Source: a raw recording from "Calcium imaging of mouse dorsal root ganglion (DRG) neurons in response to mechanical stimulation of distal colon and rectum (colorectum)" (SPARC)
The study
The authors remove the mouse colorectum with its spinal nerves and DRGs still attached, keep it in warm Krebs solution (32–34°C), and image sensory neurons while the colorectum is stimulated mechanically (distension, mucosal shear) or chemically. The aim is to characterise colorectal afferents and locate them among the ganglia.

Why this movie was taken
It is one of many recordings, not chosen for what it shows, and may be uneventful. It films the T13 DRG of mouse 20200907 (saline group; sex and age not given). The file name indicates graded distension (steps from 15 to 60 mmHg); onset times are not recorded. VGLUT2 neurons express the calcium sensor GCaMP6f (brighter when calcium rises); widefield. Only a small share of the neurons serve the colon. Left: fluorescence as deposited, reduced in size. Right: same field, aligned, rise over baseline relative to surroundings (black none, white 6%), lightly smoothed; whole-field changes are hidden, and focus shifts, movement or debris can light it up. Rings or crescents during shifts are probably dust. 175 frames, one in 7 of 1225 kept, so brief events can be missed. No time stamps (complete recordings of this series last about 30–35 s); scale not recorded.

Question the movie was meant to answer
Do any neurons in this ganglion change calcium during colorectal distension, and if so which, when and how?

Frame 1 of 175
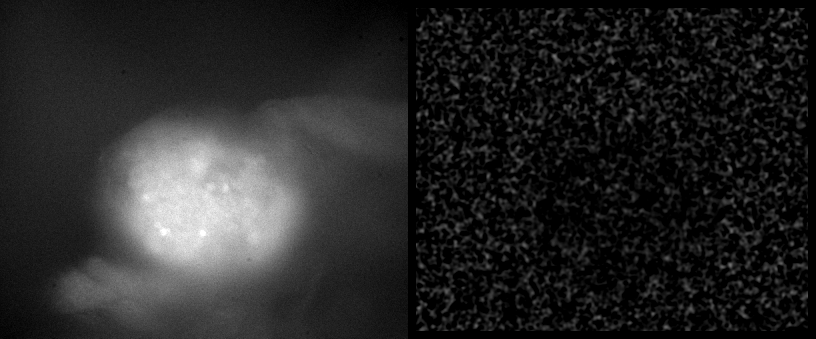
The T13 dorsal root ganglion houses the cell bodies of sensory neurons whose single axon splits, one branch running out to peripheral tissue and the other into the spinal cord. It fills the rounded mass here, and the dimmer strands leaving opposite ends are probably the spinal nerve and dorsal root. Most DRG neurons express VGLUT2, so GCaMP6f glows throughout the ganglion, and widefield light from overlapping somata blurs most cell outlines.

When distension stretches the colorectal wall, mechanosensitive endings of colonic afferents depolarise and fire. Spikes travelling up the axon can invade the soma and open voltage-gated calcium channels, so a responding neuron should brighten within a fraction of a second and fade over a second or so after firing stops. From other work, T13 colonic afferents travel mainly in the splanchnic pathway and are a small minority among neurons serving skin, muscle and other viscera, so perhaps only a few cells, or none, will respond.

The ganglion now appears to be at rest: the rise-over-baseline map shows only fine speckle, weaker over the ganglion than outside it, with no soma-sized signal. A few somata already stand out in the raw fluorescence, which could mean strong GCaMP6f expression, raised resting calcium in stressed cells, or a superficial position; brightness alone does not show firing.

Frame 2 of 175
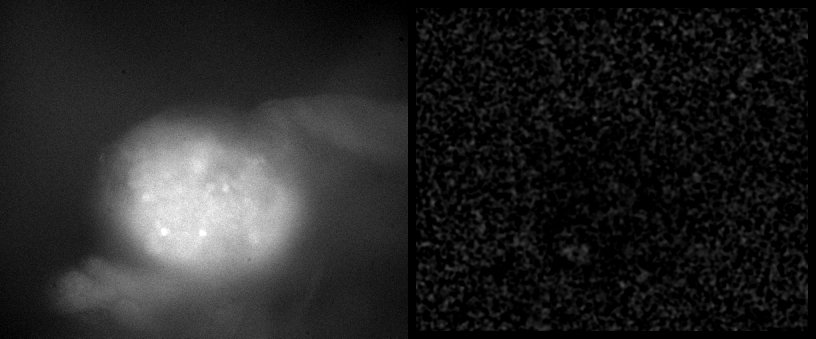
The ganglion's neurons remain largely at rest, with no soma making an abrupt calcium rise. The kept frames are probably about 0.2 s apart, if this recording ran the usual 30–35 s. That is long enough for GCaMP6f to begin reporting a burst of spikes in a soma, so the silence suggests that no strong volley reached the visible cell bodies in this interval. It cannot exclude single spikes, deep cells or firing that failed to invade the soma.

A faint, ragged patch lies near the ganglion's lower margin, just beyond one of the bright somata. Patches as strong lie outside the ganglion, but the tissue there is dim and its speckle coarser; within the ganglion this one stands above the local flicker, so noise alone is unlikely. It could be one or two blurred somata whose calcium was already raised when filming began, or slow settling or fading of that region; it is not an onset. The brightest somata stay steady without rising over baseline, which fits differences in expression, resting calcium or depth rather than a new response.

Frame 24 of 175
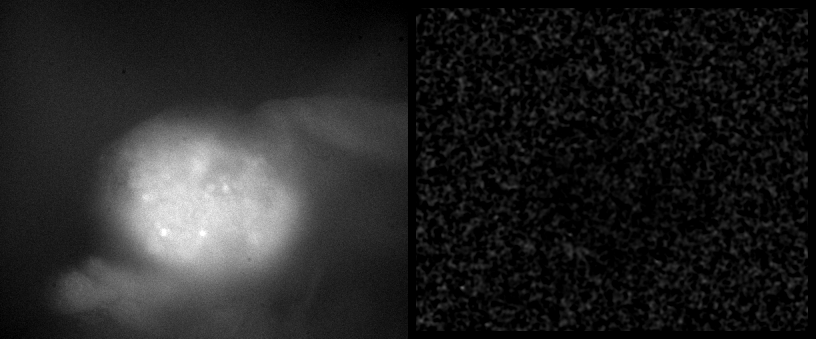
The ganglion's neurons stay without a new response for roughly another 4.5 s, if the usual recording length applies. No soma shows the sharp rise and slower decay expected when a spike train opens its calcium channels, and the brightest cell bodies hold steady.

Pressure onsets are not recorded, but the whole ganglion shifts slightly at frames 7–8 and stays displaced to now. Other distension recordings of this series, including one from a second mouse, shift at the same frame, so the first and lowest pressure step probably began there and pulled on the attached nerve. If so, about 3 s of mild stretch has not driven any visible T13 soma; its threshold may not be reached, or none of these cells serves the stretched segment.

The patch at the lower margin persists as two blurred, roughly soma-sized spots about 1% above their later level, slowly weakening. It was there before the shift, so it is no response to it. Neurons recovering from earlier firing, or slow fading and settling of that region, could both explain it.

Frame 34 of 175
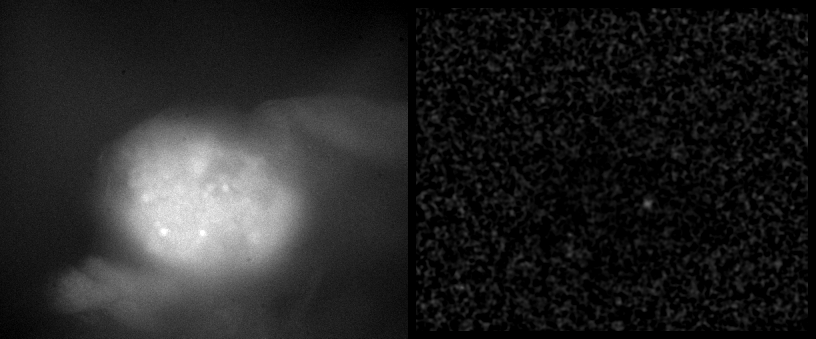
One neuron inside the ganglion has probably begun firing and is taking up calcium. A compact, roughly soma-sized rise appears at frame 29, jumping by nearly 2% within about 0.2 s beside a pair of steadily bright somata, and holds at 2–3% to now, about a second later. It stays in one place, has no dark partner as a shifted edge would, and the bright somata do not rise with it, so movement or refocusing is unlikely; settling debris is not yet excluded.

Spikes invading this soma would open voltage-gated calcium channels. In this kind of preparation a single spike usually lifts GCaMP6f by more than 3% and the signal returns within 1–2 s (PMC6513768), so a small rise that persists suggests repeated, sparse firing, seen through blur from overlapping cells.

The ganglion shifts back at frames 31–32, probably as the first pressure step is released. The neuron thus began some 4–5 s into the step, just before its end, and did not stop on release. An afferent encoding stretch would usually start nearer the onset, so spontaneous firing or a late colonic contraction fits at least as well.

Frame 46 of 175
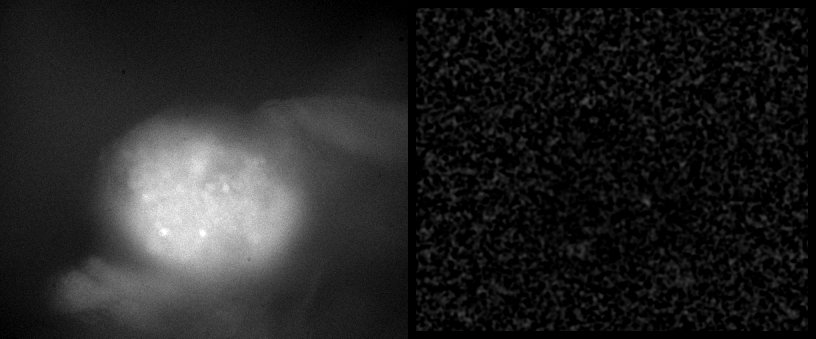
The responding neuron climbs to a peak of about 3.4% at frames 40–41, after holding its calcium raised for over 2 s, then drops to roughly half within a frame or two and now stays near 1.5–2%. A plateau this long fits a train or repeated bursts better than one brief burst, which should already have been fading by frame 34. The drop suggests that spiking has slowed, letting calcium pumps and internal stores outpace entry; GCaMP6f unbinding adds a smaller lag. The remaining half suggests it has not stopped.

The ganglion shifts again at frames 40–41, probably the start of the second, higher pressure step. The neuron's calcium was therefore highest between steps and fell as the new stretch began, the reverse of what an excited stretch afferent should do. A spontaneous bout, or contraction of the colon after the first step, explains this better; part of the abrupt drop could come from the tissue shift itself.

This rise and fall in one fixed place makes settled debris less likely. No other soma joins in, and the lower-margin patch does not follow this time course.

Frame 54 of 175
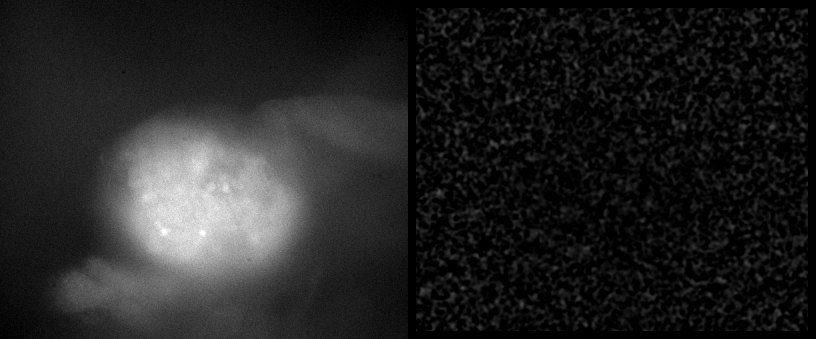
The responding neuron has not returned to rest; it keeps a calcium shoulder of around 1.3%, some 40% of its peak, while its trace beside the bright soma becomes hard to tell from the speckle frame by frame. In this kind of preparation soma GCaMP6f usually recovers within 1–2 s of firing (PMC6513768), and more than 2 s have passed since the peak. Either the cell goes on firing sparsely, each spike adding calcium before the last is removed, or calcium taken up by mitochondria is leaking back slowly. Slow local fading is less likely, because the residue is still a compact spot at the same site.

The ganglion remains in its displaced position throughout, so the second pressure step is probably still held. The neuron neither rises with it nor shuts off. No other soma gives a clear transient meanwhile.

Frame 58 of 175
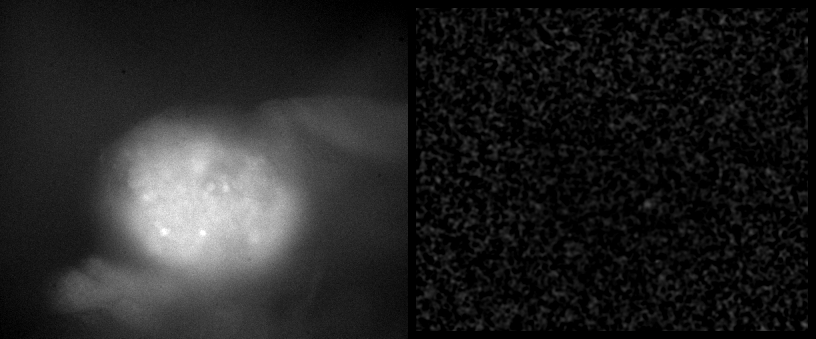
The first neuron has probably fired a few extra spikes on top of its lingering calcium. The rise beside the bright soma strengthens from about 1.3% to about 2% at frames 56–57 and is already somewhat lower now. The spot lies exactly at the earlier site, while the neighbouring bright somata do not rise with it, which favours spikes opening calcium channels in the same cell over a tissue shift, though the change is close to the noise.

The cell started from a shoulder, not from rest, so this looks like a brief increase within ongoing sparse activity, not a restart after silence. It falls in the middle of what is probably the second pressure step, some 3 s after the ganglion's shift, with no further shift alongside. A stretch afferent should respond most as pressure climbs, so irregular spontaneous spiking or a colonic contraction fits better. No other cell clearly joins in, so there is no sign of a shared volley.

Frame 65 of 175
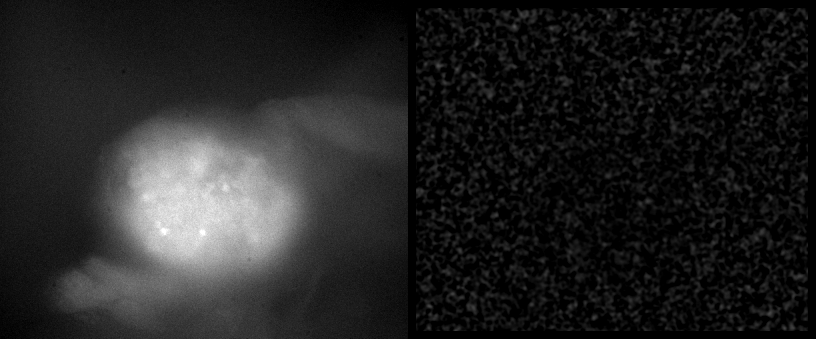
The first neuron's extra burst fades, and its calcium settles back to the shoulder it had before, around 1–1.5% above rest. The spot beside the bright soma weakens through frames 59–62 and flickers near the limit of the speckle, with brief returns around frames 63–64. With no plateau at the higher level, the cell probably fired only a few extra spikes, and its pumps and buffers cleared that small load quickly while slower, sparse firing or slow release from internal stores kept the remainder.

The ganglion jumps again at frames 64–65, probably as the second pressure step is released. The neuron gave a smaller rise during this step than around the end of the first, and a graded stretch afferent should do the opposite. Spontaneous bursting, a brief colonic contraction or a desensitised ending would all fit. No other soma responds.

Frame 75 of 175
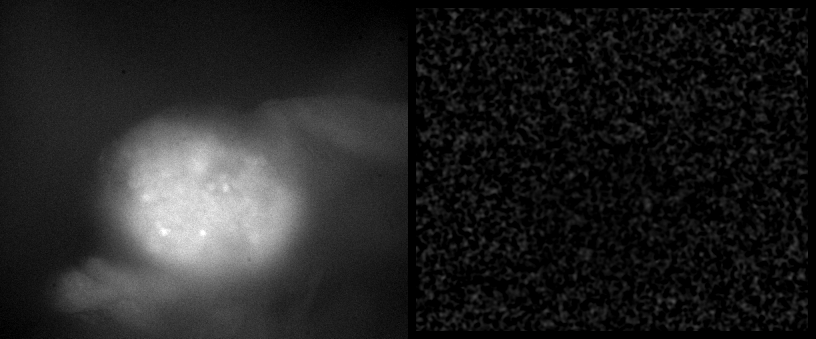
The first neuron shows a third small increase, its calcium dipping to about 0.6–1% at frames 66–68 and climbing towards 1.5–2% by frames 73–75. The faint patch that recurs inside the ganglion from about frame 70 lies at this cell's own site, so it is the same neuron and not new noise. Any firing is still too sparse to rebuild the first plateau.

The ganglion shifts sharply at frames 73–74, probably as the third pressure step begins. The cell's rise starts a little before this, and movement could distort a signal so small, so I would not call it a stretch response. A stronger step would be expected to drive a stretch afferent clearly harder.

A patch at the ganglion's upper margin in frame 70 does not persist and is probably noise. The blurred lower-margin spots, slowly weakening all along, become hard to detect near the same time. No other soma makes a clear transient.

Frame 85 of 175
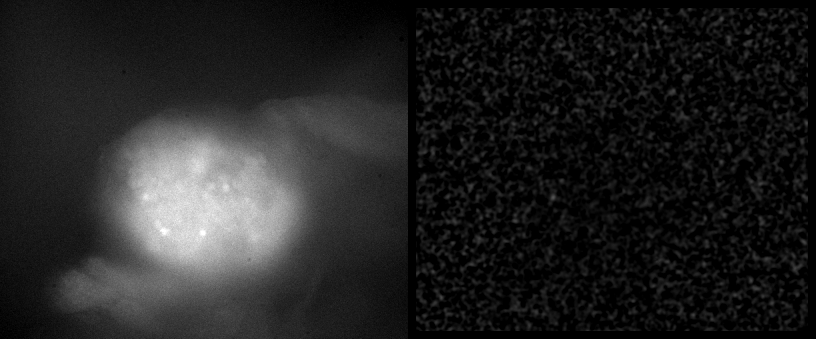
The first neuron holds its small calcium rise near 2% through frames 76–78, then drops almost to rest at frames 81–82 and recovers to about 1–1.5% by now. These swings are slow and weak, as a few scattered spikes would give, and the cell's position is unchanged.

A second neuron begins to brighten: a bright soma near the ganglion's edge, on the side of the short, ragged strand. It rises from frame 83 and is a compact spot by now, about 1–1.3% up. With so few frames, noise or a slight focus change on an already bright cell remains possible; real calcium entry should persist or grow.

The ganglion has stayed displaced since frames 73–74, so the third pressure step is probably held. The second neuron would then be starting some 2 s into it, late for a response to the pressure rise but possible for a high-threshold ending or one excited by contraction. No shared volley accompanies it.

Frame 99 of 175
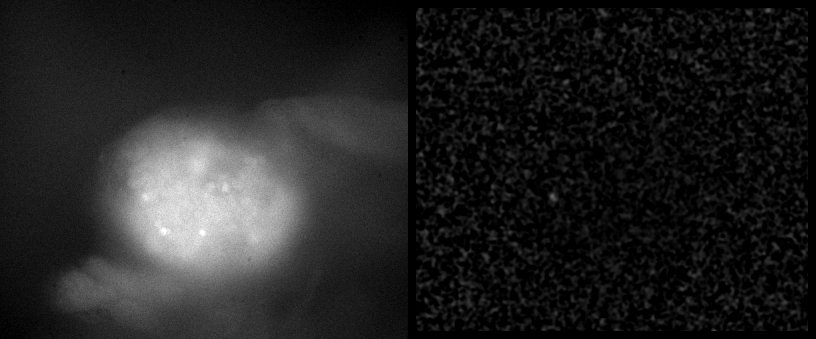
The second neuron is clearly taking up calcium: the bright soma near the ganglion's edge climbs to between 2 and 3% by frames 90–92 and holds around 2% to now, about 3 s after it began if the usual recording length applies. The signal is a compact, single bright spot without a dark partner, and the other bright somata do not rise with it, so refocusing or movement is unlikely.

The build-up over more than a second suggests that spikes arrive repeatedly, each adding calcium before the pumps remove the last. The plateau then means entry and clearance roughly balance. The first neuron was still slightly raised until about frame 90 and sinks to rest over the same seconds, so the two overlap briefly.

The ganglion shifts at frames 97–98, probably as the third pressure step is released, yet the second neuron does not drop with it. It rose late in a probable step and outlasts it, which fits a high-threshold or contraction-driven afferent only loosely; spontaneous firing, or slow calcium leak in a stressed soma, explains it equally well.

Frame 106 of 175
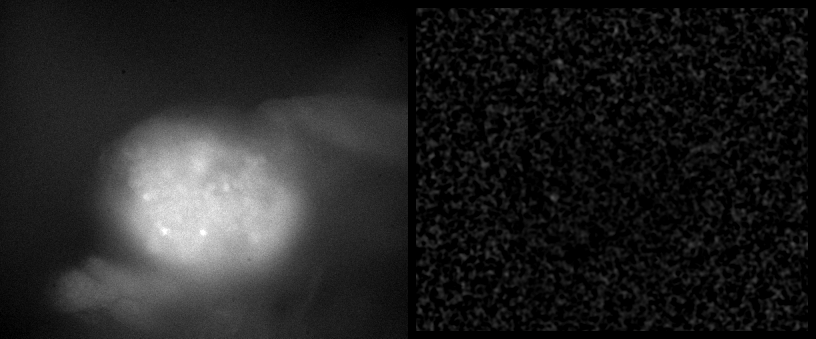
The second neuron is starting to clear its calcium, slowly. The bright edge soma falls from a little over 2% to roughly 1.5% through frames 101–106, so about two thirds of the rise remains. With less entry through voltage-gated channels, pumps and internal stores would draw calcium down; a decline this slow, against a usual recovery of 1–2 s after firing in this preparation (PMC6513768), suggests that sparse spikes continue or that internal stores are releasing calcium.

The ganglion shifts strongly at frames 105–106, probably as the fourth and highest pressure step begins, and the second neuron does not rise with it. That weakens the case that stretch drives it, unless its ending has adapted.

The first neuron is now at rest, having been slightly active while the second began. If distension drives both cells, they must differ in threshold, adaptation or the part of the colon they innervate; independent spontaneous firing explains the mismatch at least as simply. No other soma responds.

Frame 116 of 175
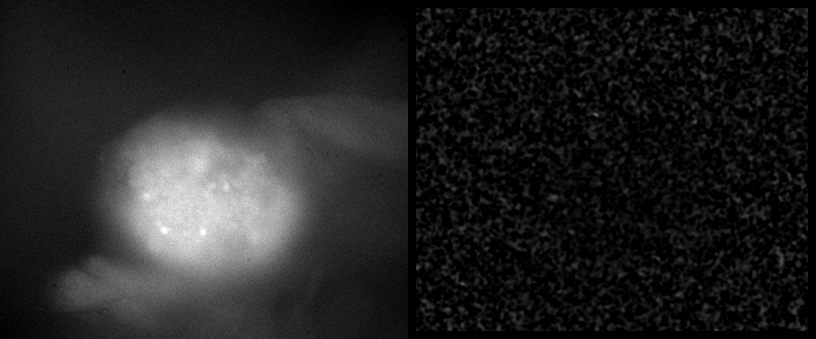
The second neuron has not returned to rest and keeps roughly 60% of its earlier calcium rise. Its signal at the bright edge soma dips to about 1.1–1.2% by frames 111–112, recovers slightly at frames 113–114 and is near 1.4% now. These changes only just exceed the flicker, so I would not call it a new bout.

A soma simply emptying its calcium should fade steadily and within a couple of seconds. The long shoulder therefore leans towards occasional spikes, each adding a little calcium before the pumps remove it, or slow return of stored calcium from mitochondria. The compact outline argues against a general drift.

The ganglion stays displaced, so the highest pressure step is probably being held, yet neither this cell nor the silent first neuron rises. A brief patch beyond the ganglion's far edge does not last and is probably noise. There is still no sign of a shared volley to pressure.

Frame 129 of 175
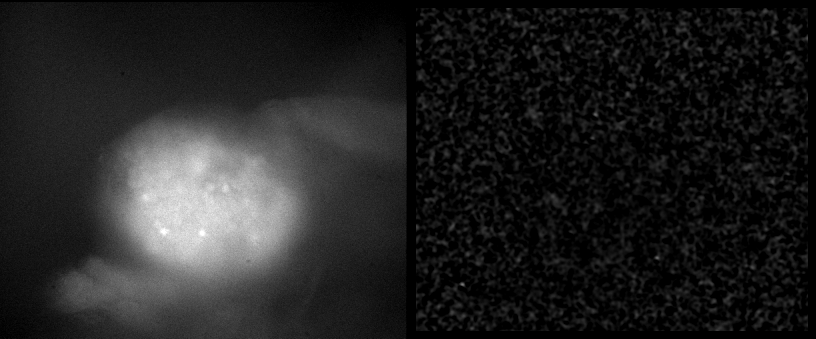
The second neuron stays on a low calcium shoulder of about 1–2% through this interval, roughly 2.5 s if the usual recording length applies. Its spot at the bright edge soma is ragged, weaker around frames 119–121 and a little stronger around frame 125, without a new plateau. Sparse spikes or slow release from internal stores could hold it there.

Close beside it, toward the ganglion's centre, a second small spot grows from about frame 119, is clearest at frames 124–126 at roughly 1–2%, and fades by now. It could be a neighbouring neuron giving a brief response. But over frames 119–128 the whole ganglion jerks more than anywhere earlier, and an edge between cells shifted in this way can look the same, so it is only a weak candidate.

The jerking falls late in what is probably the highest pressure step, as if the colon were straining or contracting against it. The first neuron stays silent. Tiny sharp specks at the ganglion's upper margin and on the ragged strand are smaller than a soma and probably dust.

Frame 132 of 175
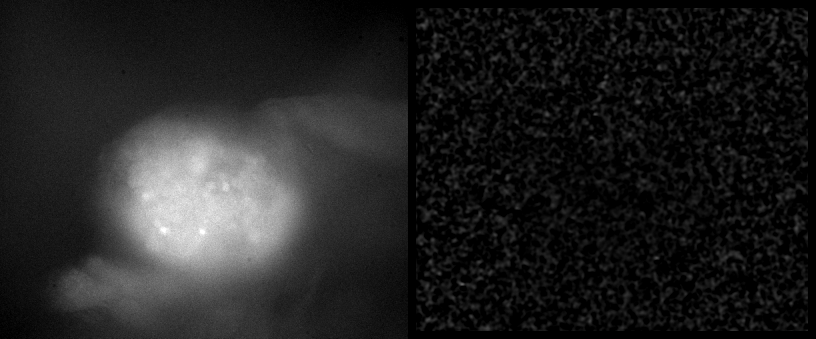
The ganglion's neurons make no new calcium rise over this half-second, if the usual recording length applies. At the bright edge soma the second neuron's signal is harder to pick out, but still averages a little over 1%, so its remaining calcium has not yet been shown to clear. The first neuron is silent.

The ganglion shifts again by frame 132, probably as the highest pressure step is released; pulling on the nerve ends, and no soma fires in answer. Movement of this size makes faint signals at single sites unreliable here.

The tiny speck at the ganglion's lower margin lies next to a small dark dot in the raw fluorescence, so it is more likely dust displaced relative to the tissue than a cell clearing calcium. The speck on the ragged strand, where somata are not expected, fades similarly.

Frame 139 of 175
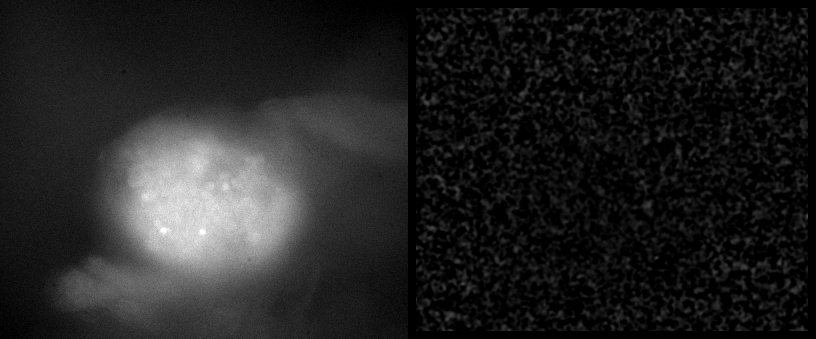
The first neuron begins to take up calcium again. At its old site beside the pair of bright somata, fluorescence leaves baseline at about frames 134–136, passes 1% by frame 137 and stands as a faint compact fleck now. It is weak in any one frame, but the climb over a second at the same place makes noise unlikely. Such a gradual start suggests scattered spikes adding calcium slightly faster than the pumps remove it, unlike the abrupt jump of this cell's first bout.

The rise starts roughly half a second to a second after the ganglion shifted back, so it probably follows release of the highest pressure step and not its onset. Rebound of the emptied colon could excite an afferent at such a moment; chance timing of spontaneous firing, or slow relaxation of the tissue, is also possible.

The second neuron dips to near rest at frames 133–134 and then shows about 1% again, too faint to separate sparse spikes from movement. The other bright somata glow without rising.

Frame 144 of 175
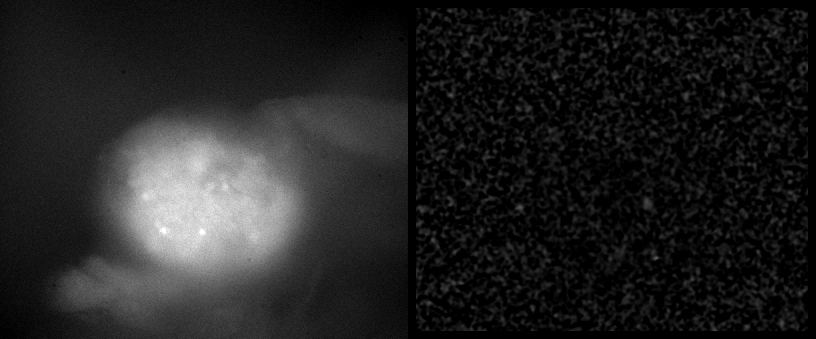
The first neuron is building up calcium again. Its compact, soma-sized rise close to the pair of bright somata reaches about 2% by frame 141 and stays there to now, in exactly the place where it fired earlier, so this is the same cell and not a third responder. Neither bright soma rises with it, and the spot has no dark partner, which argues against refocusing or movement.

The slow climb over more than a second suggests sparse spikes adding calcium faster than the pumps remove it, rather than an abrupt volley. The ganglion has been almost still since it shifted back about 2 s ago, so the cell is probably firing with the colon unpressed. That is hard to explain as encoding of stretch; rebound contraction after the last step or spontaneous firing fits better.

The second neuron keeps a faint remainder of about 1% at the bright edge soma, barely above the flicker. The tiny speck at the lower margin again lies by the dark dot and is probably dust.

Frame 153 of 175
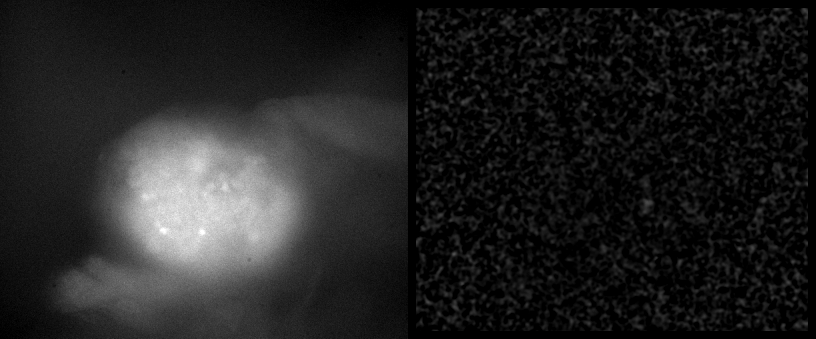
The first neuron has kept its calcium raised and now shows a slight dip. Its compact rise beside the pair of bright somata reaches about 2.5% by frames 147–151, then eases to about 2% at frames 152–153, where it looks weaker and blurred. Persistence in one place for over 2 s makes calcium entry convincing. A plateau fits continued or repeated spiking, with entry through voltage-gated channels roughly balancing removal by the pumps; the dip suggests that firing has slowed briefly, but it is too slight to call recovery.

The bright pair shows no matching rise and the ganglion barely moves, so refocusing or movement is unlikely. The second neuron fades to about 0.5% and flickers up at frames 151–152, too briefly and weakly to count as a bout. With pressure probably released since about frame 132, the first neuron is firing alone without stretch, which favours a spontaneous bout or an after-contraction of the colon.

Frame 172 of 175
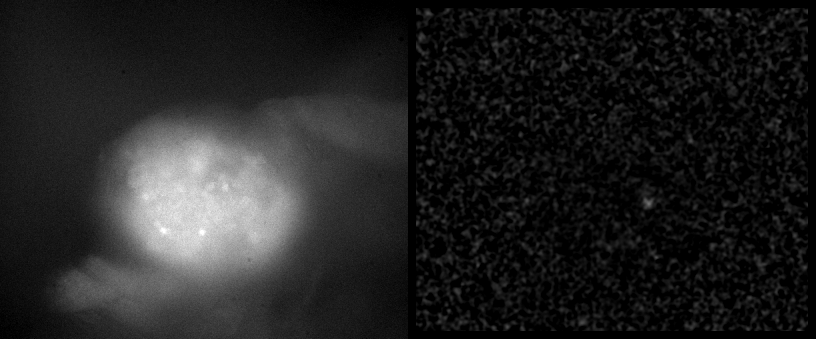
The first neuron has strengthened its firing, so the dip of the last note was at most a brief lull. Its calcium stays near 2% to frame 157, climbs to 3–3.5% by frames 158–160 and holds there to frame 171, matching the peak of its first bout, with a slight drop now, about 7 s after this rise began if the usual recording length applies.

A dip followed by renewed rise fits fluctuating spike input, with fresh calcium entry outpacing the pumps, better than passive emptying after one burst. A faint streak runs from the soma alongside the bright pair and is clearest at frames 164–168. It could be the cell's own stem axon filling with calcium, a neighbouring cell or blur.

The ganglion lies nearly still, with no sign of a further pressure step, so this long bout runs without detectable stretch. Sustained spontaneous firing, or slow contraction of the emptied colon, fits better than a slowly adapting response to pressure. The second neuron is almost at rest and no other soma clearly joins in.

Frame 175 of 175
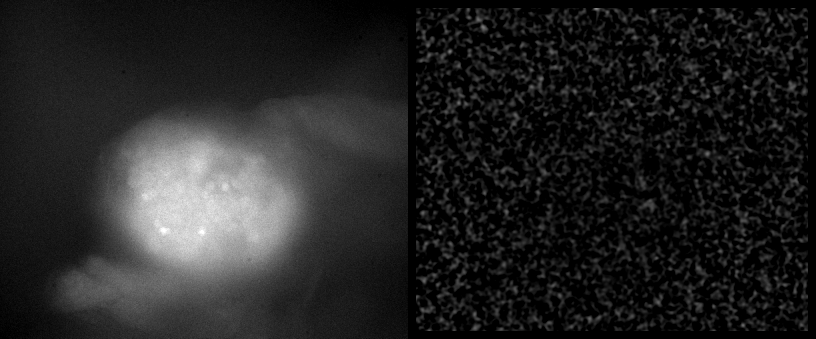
The first neuron still holds raised calcium as the recording ends. Its fluorescence stays about 2.5–3% above rest through frame 174 and near 2.4% in the last frame, where coarser speckle across the whole field hides the spot in the rise map without showing clearance. Spiking may be slowing but still admits calcium, and recovery goes unseen.

Over the movie two somata gave convincing calcium rises lasting seconds: this one, active early, weakly in the middle and again at the end, and the edge soma in between, which is now near rest. The ganglion's small shifts suggest four pressure steps, yet neither cell rose at each step or grew with step order, and this last bout began only after the final shift back. In other work about half of mechanosensitive splanchnic afferents are mesenteric, often rapidly adapting and of high threshold (PMC6288476), which such slow bouts resemble poorly. Spontaneous firing or contraction of the colon is the likelier source, though distension is not excluded.

